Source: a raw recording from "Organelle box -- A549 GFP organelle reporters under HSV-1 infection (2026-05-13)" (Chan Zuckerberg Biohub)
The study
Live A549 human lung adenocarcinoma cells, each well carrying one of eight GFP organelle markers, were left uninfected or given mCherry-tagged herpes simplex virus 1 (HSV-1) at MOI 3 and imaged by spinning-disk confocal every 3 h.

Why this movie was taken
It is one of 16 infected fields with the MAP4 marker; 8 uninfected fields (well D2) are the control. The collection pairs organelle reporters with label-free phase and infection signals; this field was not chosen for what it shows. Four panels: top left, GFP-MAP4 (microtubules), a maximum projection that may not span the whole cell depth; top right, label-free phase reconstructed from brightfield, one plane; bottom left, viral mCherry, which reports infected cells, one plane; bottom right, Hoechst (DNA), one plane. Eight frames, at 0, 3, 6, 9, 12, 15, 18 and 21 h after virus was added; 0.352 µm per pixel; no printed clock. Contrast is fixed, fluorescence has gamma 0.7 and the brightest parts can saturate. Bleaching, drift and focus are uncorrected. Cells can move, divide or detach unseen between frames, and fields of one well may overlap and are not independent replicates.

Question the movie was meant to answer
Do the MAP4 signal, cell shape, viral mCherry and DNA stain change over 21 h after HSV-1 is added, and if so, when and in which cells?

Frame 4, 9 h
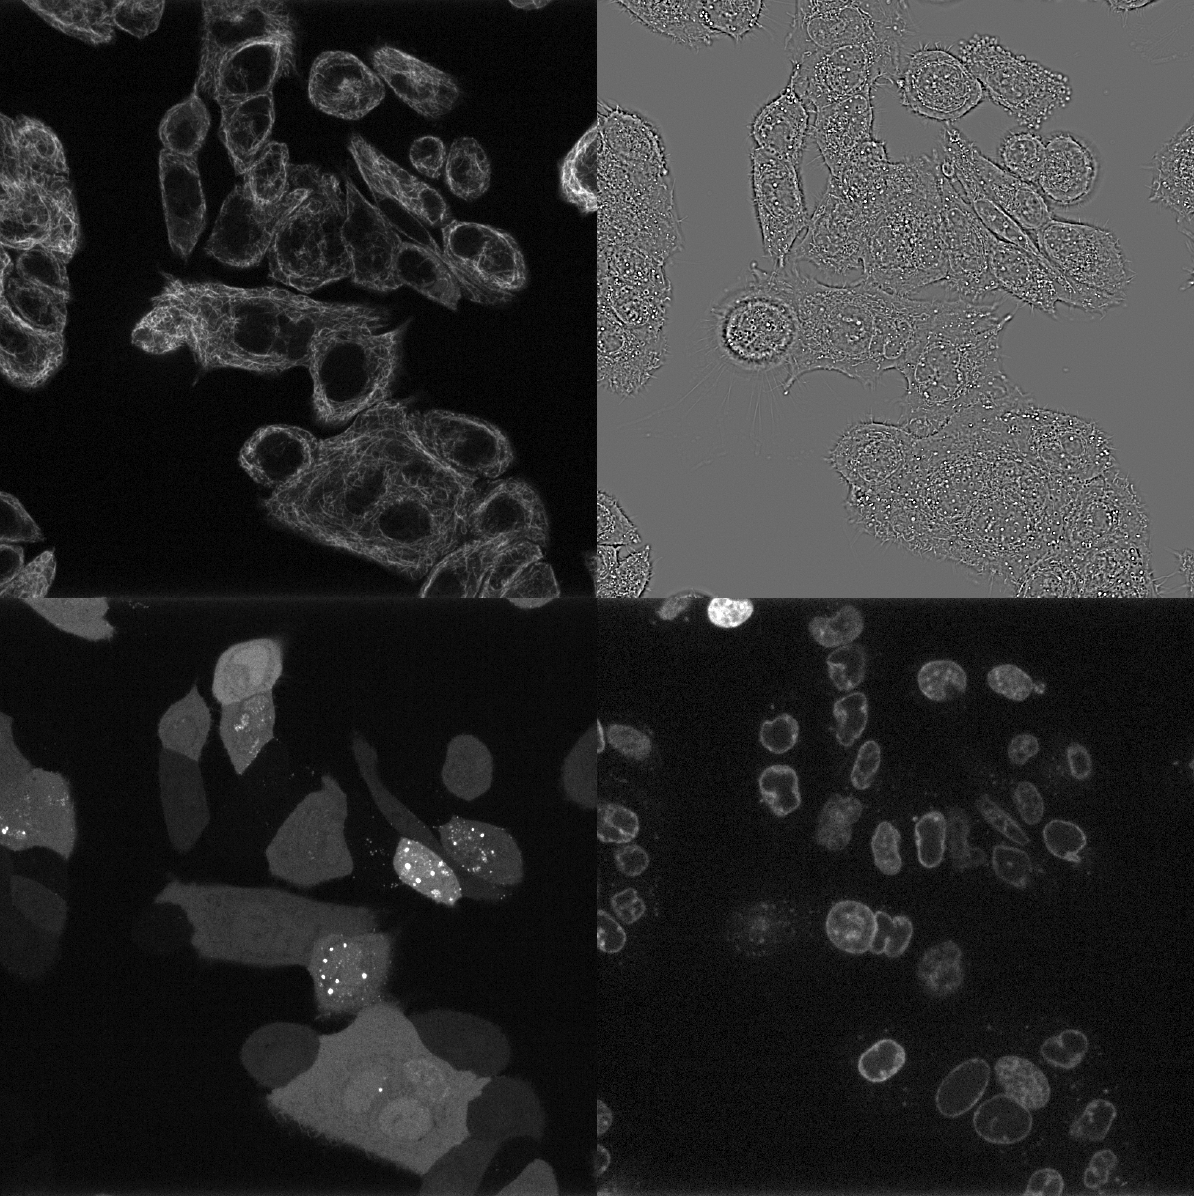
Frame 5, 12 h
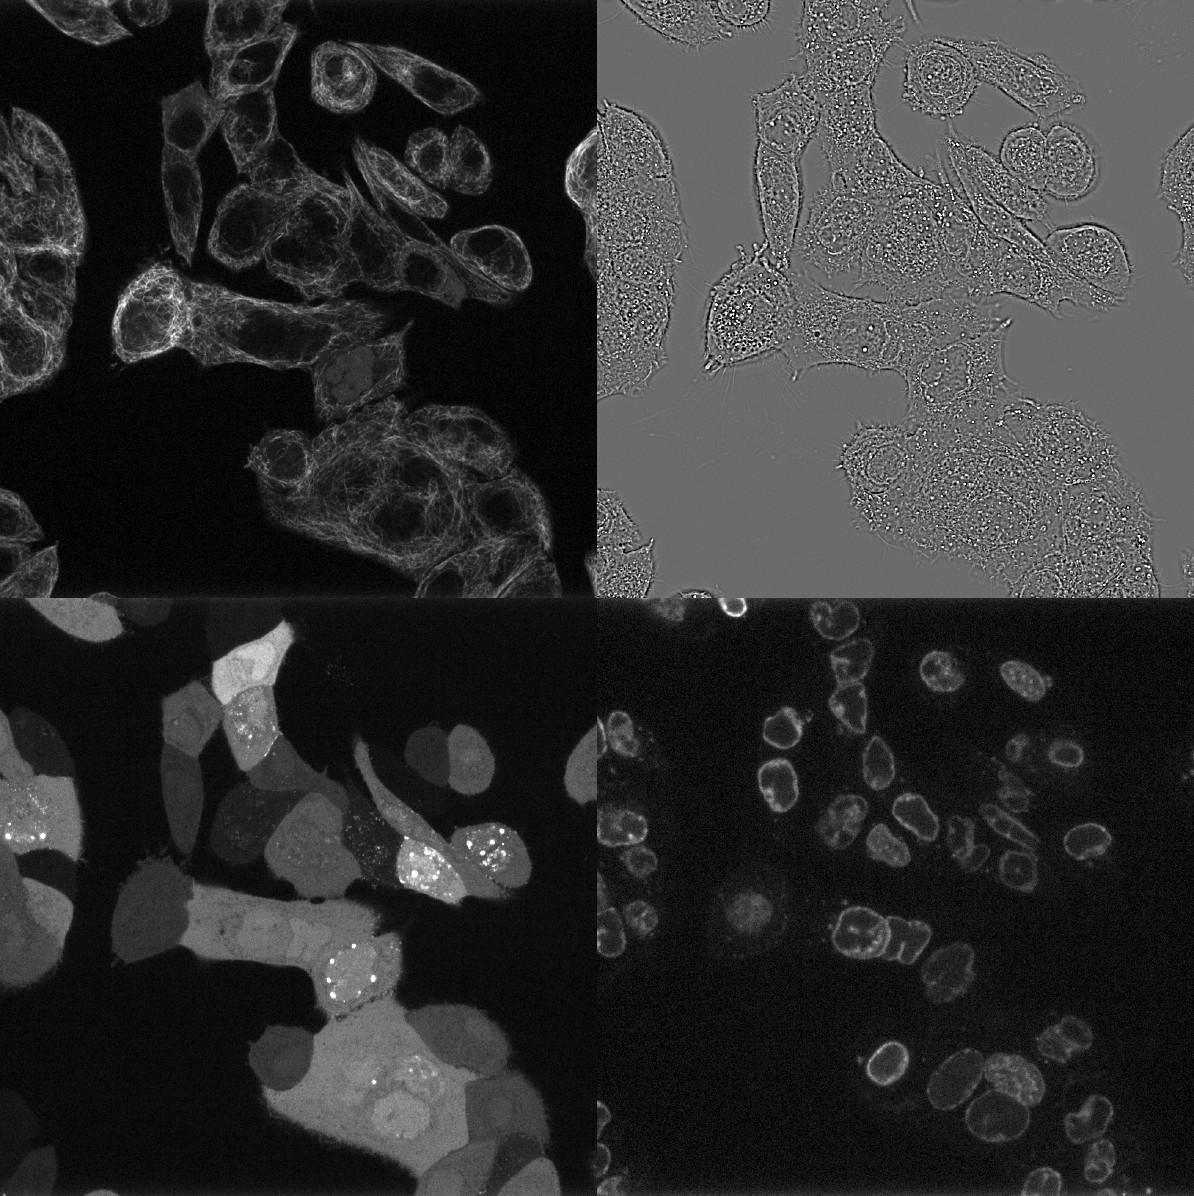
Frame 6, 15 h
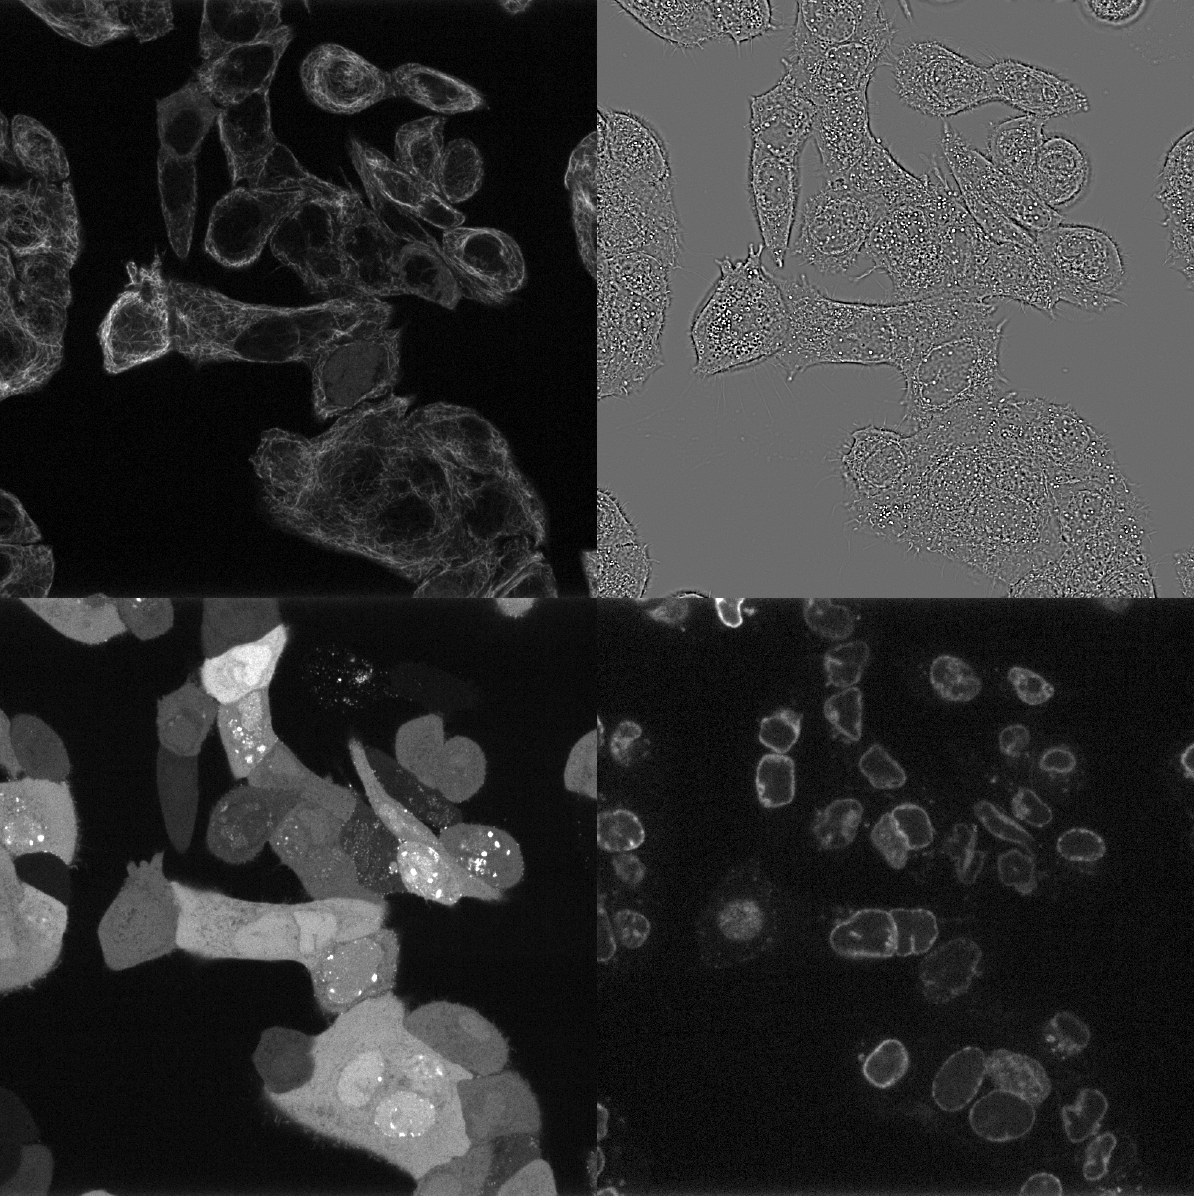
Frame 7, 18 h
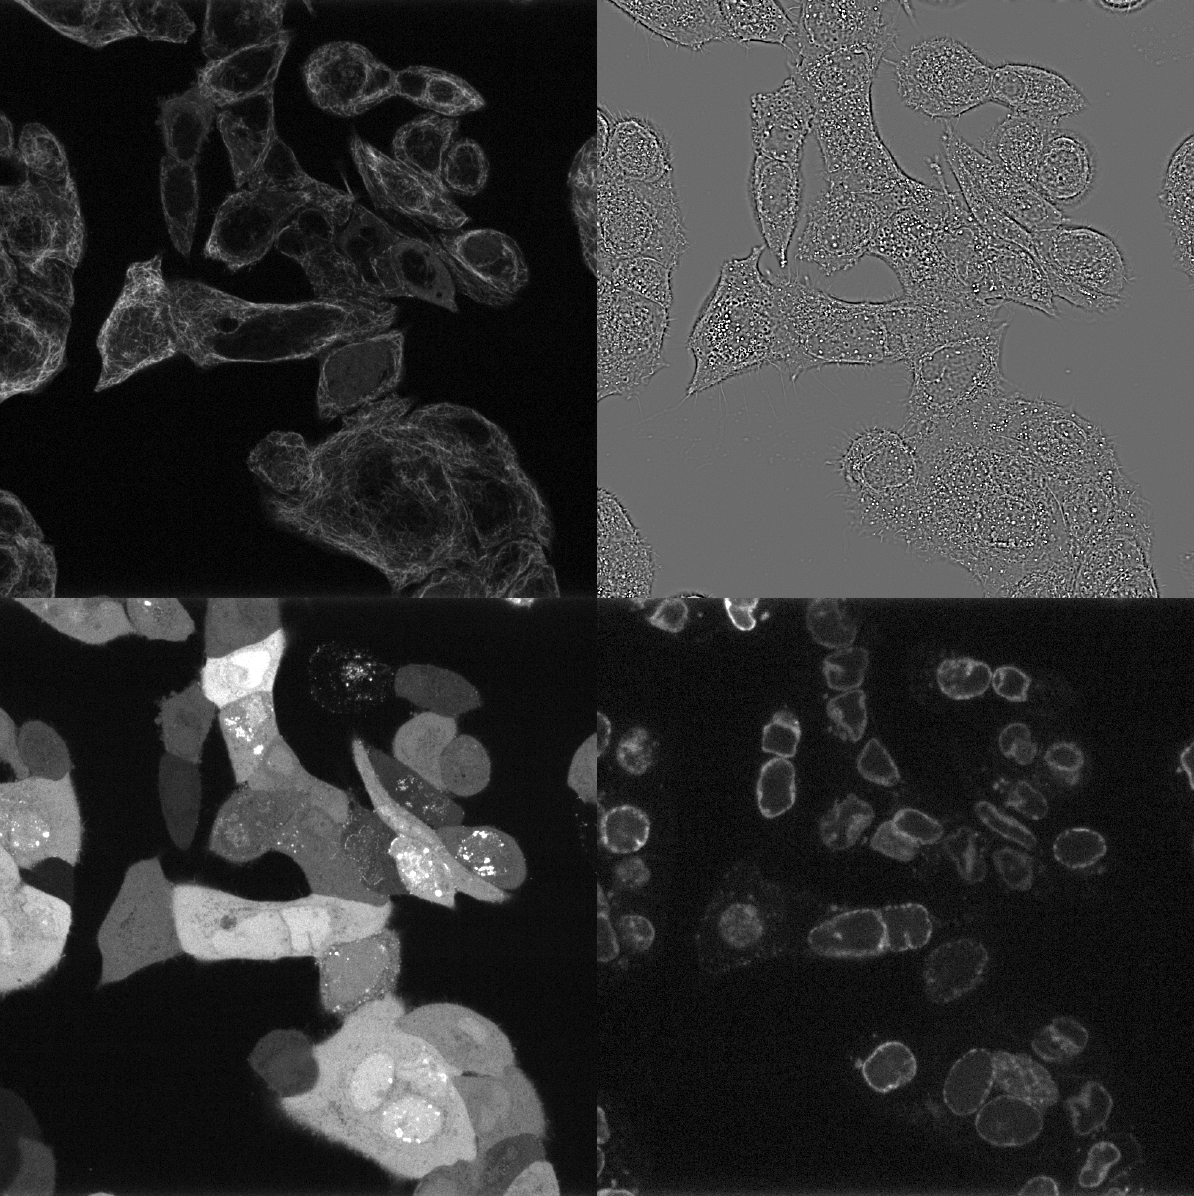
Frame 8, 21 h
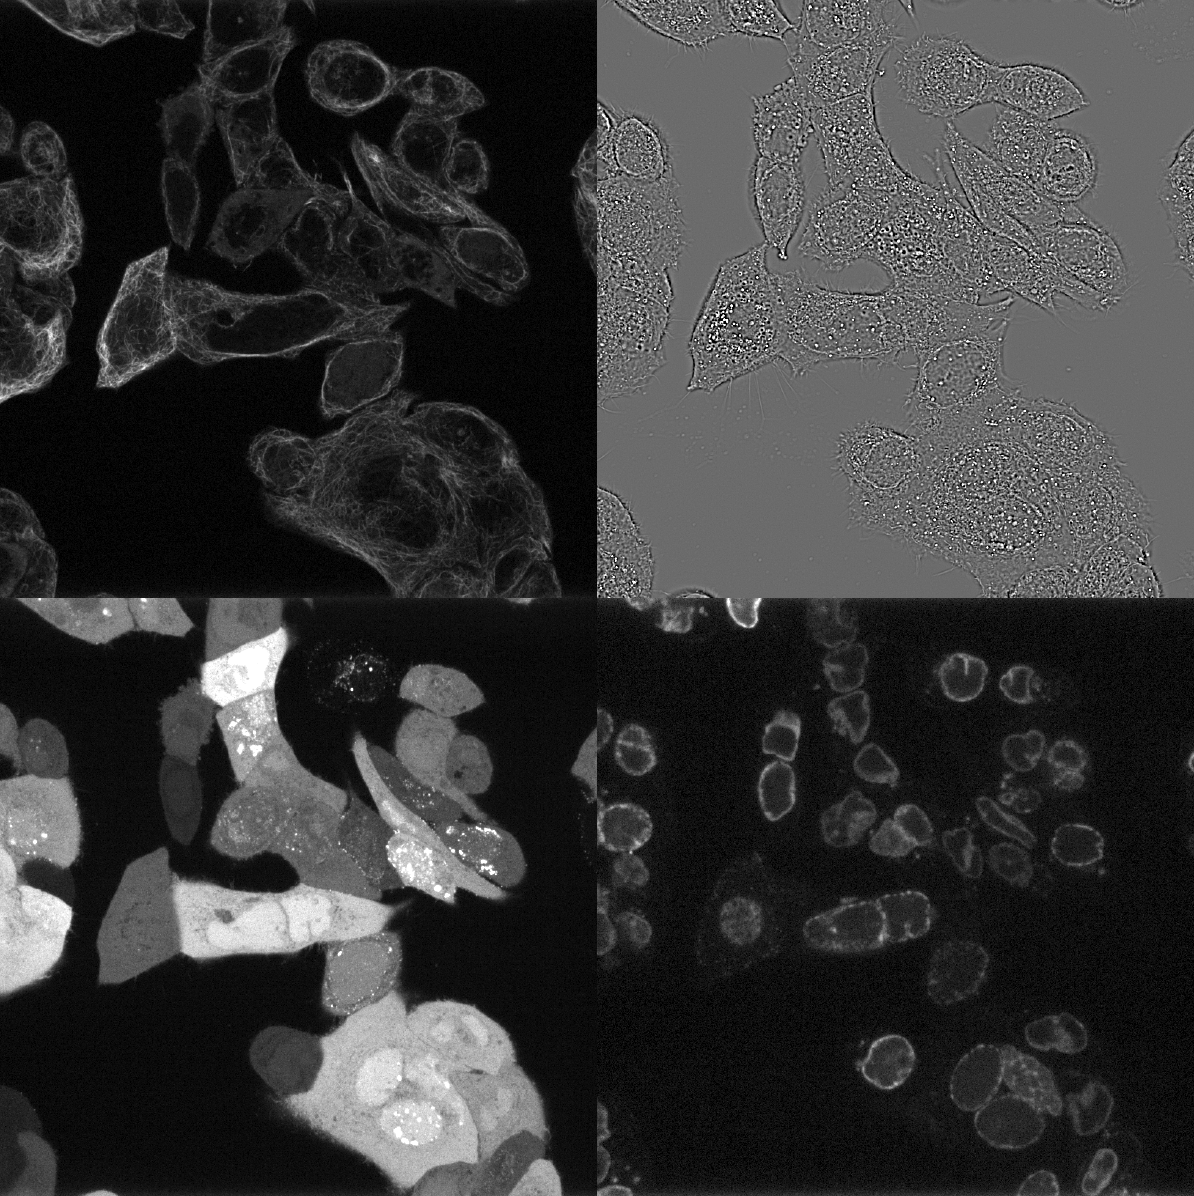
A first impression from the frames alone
MAP4 floods the nucleus while cytoplasmic filaments persist. Nuclear MAP4 rises about sixfold between 9 and 12 h in one cell and stays high. A second cell does the same by 18 h, still with filaments around the nucleus. MAP4 is a large, normally cytoplasmic protein, so this suggests selective import, a widened pore or a break in the envelope without general microtubule collapse. Most strongly expressing cells, including both syncytia, do not clearly show it.

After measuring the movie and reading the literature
Herpes-infected nuclei suddenly fill with a microtubule protein
In about one in ten of the nuclei that could be outlined in herpes-infected lung cells, a microtubule protein normally kept out has filled the nucleus by 18 hours, while the DNA rim still looks closed; three other infected cells with the same protein loose in their cytoplasm kept dark nuclei.

The cause is untested: the dataset has no pore or lamina marker, no size-calibrated probe and no GFP blot, and the movie is a maximum projection without its stack.

What is seen is firm. In uninfected A549 cells GFP-MAP4 outlines microtubules and leaves interphase nuclei dark. In the infected main movie, cell A's nucleus is dark at 9 h (0.95) and filled at 12 h (9.56), then fades to 5.26 by 21 h. The fill matches the Hoechst rim and filaments surround it. Cell C fills over two intervals, 1.11 to 5.15. Both of the first reader's cells are confirmed.

Scoring every segmented nucleus at 18 h by eye gave 11 filled of 119 in four infected fields and 0 of 117 interphase nuclei in two uninfected fields. All four infected fields contribute, including C_2_6, which I first called negative. They share one well and may overlap; scoring was unblinded; and nuclei under filaments cannot be judged. The count is therefore not a rate. Seven of eight tracked cells fill between adjacent frames, mostly from 12 to 15 h; 3 h sampling cannot tell rupture from leak.

Projection is the artefact to fear. It accounts for several rejected candidates and possibly one bright syncytium disc, but not easily for a flat fill bounded by the chromatin rim in a nucleus that was dark 3 h before. Bleed-through fails, since three syncytium discs with about twice the mCherry stay GFP-dark. Mitotic control cells look different.

The informative contrast is a third kind of cell. Three cells have diffuse cytoplasmic GFP yet nuclear levels only 0.12-0.34 of it; seven filled cells at 18 h sit at 0.87-1.17. Diffuse MAP4 is not enough; something else must change. Near-equality suits a lost barrier. Two measurements speak against simple leakage: cell A begins at 2.17 and C_2_11 d reads 1.70 at 15 h, above the mCherry ratios of 1.32 and 1.11. Import, retention, or a fragment formed only in filling cells remain possible. The mCherry ratio does not distinguish the groups, and nuclear swelling does not track the event consistently.

The nearest known work, opened, reports dilated and impaired nuclear pores in HSV-1-infected Vero cells at 12-16 h; a review favours another capsid exit route. ICP0 can dismantle microtubules. Ten searches found no live report of MAP4 entering infected nuclei. A leaky envelope late in infection is a known kind of event; live per-cell timing and the dissociation from diffuse MAP4 are what remain new. Inert proteins above and below the pore limit, imaged in 3D every few minutes, would decide.

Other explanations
1. Active import, blocked export or nuclear retention of MAP4: ~0.25. For: early ratios of 2.17 and 1.70 (2 cells). Against: 7 of 7 cells near equality at 18 h. Not excluded.
2. A GFP-bearing fragment or small construct diffusing through intact pores: ~0.18. The construct is not described. Against: 3 of 3 cells with diffuse GFP keep dark nuclei, so a fragment would have to arise only in filling cells. Needs a blot.
3. Projection of cytoplasm over the nucleus: ~0.05 for the clear cases. GFP is a maximum projection and no z-stack was available. Against: flat fill bounded by the Hoechst rim, dark to filled in the same cell, and dark nuclei elsewhere. It does explain rejected candidates and may explain the unresolved syncytium disc.
4. Bleed-through, bleaching, display: <0.02. Three syncytium discs with about twice the mCherry are GFP-dark.
5. Mitosis: ~0.01. The two mitotic control cells at 18 h have condensed chromosomes.

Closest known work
Nearest: PMC6584977 (opened): HSV-1 in Vero cells dilates and impairs nuclear pores by 12-16 h, aided by Us3. Same: virus and timing. Differs: fixed-cell electron and super-resolution microscopy and outward capsid release; the passages read show no inward entry of a host protein and no MAP4. What is left as new: live, per-cell timing of MAP4 entry, and its dissociation from diffuse cytoplasmic MAP4.
PMC2882321 (opened): ICP0 dismantles microtubules; could supply unbound MAP4. Tubulin stain, no nuclear entry in passages read.
PMC7948757 (opened): live staging of microtubule remodelling in HSV-1 with SiR-tubulin; no nuclear entry in passages read.
PMC5378911 (opened): infected nuclei enlarge and marginalised chromatin has channels; no leakage test in passages read.
PMC8706699 (opened): review favouring envelopment/de-envelopment over exit through impaired pores.
PMC6451007 (opened): CRM1 export keeps tubulin out of nuclei; relevant to rival 1, no virus or MAP4 result in passages read.
PMC6406291, PMC9262197: opened; nothing on inward leakage in passages read.

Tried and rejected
Automatic thresholds missed visible cases and flagged filament-covered and mitotic control nuclei; replaced by eye scoring of every segmented nucleus at 18 h with time-course checks of doubtful ones. Automatic tracking of cell A failed after 12 h. A check gave no output and was rerun as 23. C_2_6 cytoplasm discs in a check (0.65, 0.0) were misplaced and are replaced by the annulus of a check. Nuclear swelling as trigger: cell A grew 232 to 387 um2 at its step, but C_2_11 b only 215 to 228, so no consistent link. mCherry nucleus/cytoplasm does not separate the groups. Corrected: C_2_6 is positive, not negative. The reader's sixfold is tenfold in linear units.

